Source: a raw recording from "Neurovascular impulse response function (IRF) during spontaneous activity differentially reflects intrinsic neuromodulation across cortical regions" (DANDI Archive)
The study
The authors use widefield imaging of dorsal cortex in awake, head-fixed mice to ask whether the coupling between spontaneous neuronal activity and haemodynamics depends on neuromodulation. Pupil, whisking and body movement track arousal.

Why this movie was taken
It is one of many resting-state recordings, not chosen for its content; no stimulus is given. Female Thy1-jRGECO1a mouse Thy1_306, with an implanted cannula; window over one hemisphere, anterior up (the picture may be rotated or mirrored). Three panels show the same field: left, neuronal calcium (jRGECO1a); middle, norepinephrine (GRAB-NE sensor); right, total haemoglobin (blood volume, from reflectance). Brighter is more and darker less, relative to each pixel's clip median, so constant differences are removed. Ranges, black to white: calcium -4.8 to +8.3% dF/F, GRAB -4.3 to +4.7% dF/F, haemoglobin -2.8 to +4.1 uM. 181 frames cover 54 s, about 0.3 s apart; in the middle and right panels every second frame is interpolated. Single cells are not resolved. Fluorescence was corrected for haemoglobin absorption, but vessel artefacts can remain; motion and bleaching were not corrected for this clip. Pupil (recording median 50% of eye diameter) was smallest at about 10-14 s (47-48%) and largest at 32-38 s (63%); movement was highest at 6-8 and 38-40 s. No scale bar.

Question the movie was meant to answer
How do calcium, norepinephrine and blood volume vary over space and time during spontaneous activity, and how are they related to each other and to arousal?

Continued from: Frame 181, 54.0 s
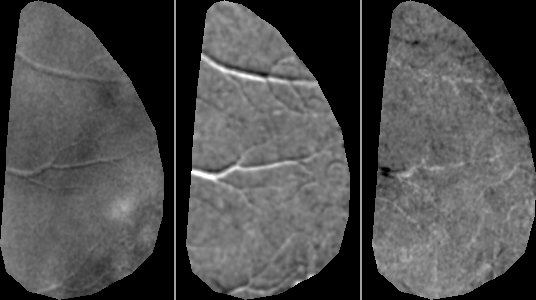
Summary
Excitatory cortical neurons fire in local bursts, pial arteries supply them, and locus coeruleus axons release norepinephrine broadly. Bursts usually rose and fell within about 0.3-2 s, often beside suppressed tissue, which suits recurrent excitation cut short by inhibition or adaptation; the largest, central from 28.8 s, fluctuated for about four seconds.

Several bursts were followed by extra blood over the same territory: posterior near 10.5 s, central at 19.5-20.4 s, anterolateral at 25.5-26.4 s, and the strongest from 28.8 s, with arteries full by 30.0 s. Local blood followed local calcium best at 0.6-1.2 s.

From about 33 s, as the pupil widened, tissue norepinephrine rose across the hemisphere and blood drained. Until about 48 s norepinephrine was mostly high, calcium was raised on average, and blood was often but not continuously low (35.4, 40.8, 45.6 s). Bursts still drew local blood, anterolaterally at 36.6 and 39.6 s and posteriorly at 44.4 s.

From 49.5 s most neurons fell silent. Central cortex lost blood until 50.4 s, then arteries everywhere refilled, peaking at 51.6 s. By 54.0 s all three signals were near their medians.

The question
The movie answers partly. Calcium is patchy and fast, norepinephrine more even, and blood volume combines local filling with hemisphere-wide swings. With the shared swing removed, local calcium predicts local blood about a second later (r about 0.55), with similar gain before 28.5 s and in the high-norepinephrine state (about 0.13 uM per 1% calcium), so local coupling was not visibly weakened. The hemisphere-wide average does the opposite: blood tends to fall after high calcium and rise after low calcium (r about -0.4). Another clip of this mouse and one of a second mouse show a positive relation, so this is not a rule. Slow averages of calcium and norepinephrine both follow the pupil (r about 0.75), and noradrenergic axons do so in other mice (PMC5105162, PMC10238096); with one slow episode this is suggestive. Opposition between norepinephrine and blood is clearest at 33-35.4 and 46.8-48 s. Counterexamples are 23.4 s (both low), 36.0 s (norepinephrine peak as blood recovers), 45.0-45.6 s (blood falls first) and 52.2-53.4 s (both fall). A sensor that cannot bind norepinephrine also fluctuates by 0.5-1%, so brief GRAB-NE swings are not secure. Nothing here proves that norepinephrine constricts the vessels.

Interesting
1. Three hemisphere-wide fillings peaked 0.6-0.9 s after a shared calcium trough: 10.8, 27.0 and, largest, 51.6 s. The first met the smallest pupil, and the last followed the stillest moment. Waning constriction, conducted dilation, inhibitory neurons or brief drowsiness could cause them; sleep dilates cortical arterioles strongly (PMC7758068). I am fairly sure of the sequence but not of its cause. EEG, two-photon arteriole diameter and adrenergic blockade through the cannula would separate these.

2. Norepinephrine's largest local dips and rises form an anteromedial ring and a posteromedial ring. Both follow local blood (r about -0.85 and 0.95), recur in another recording of this mouse, and resemble a blood-following ring seen with the norepinephrine-insensitive sensor. They are very probably haemoglobin error, a known hazard of such imaging (PMC12119086), not regional release. Mapping sensor expression and depth would show why the two signs differ.

3. Posterolateral cortex was suppressed while neighbours or the central population fired (0.0, 19.2-19.8 s) and was spared by the largest burst (30.0 s), though the exact spot shifted. This suggests inhibition between areas; confidence is low to moderate. Its own frequent bursts could raise its median and exaggerate the suppression. Imaging interneurons, or silencing the central area, would test it.

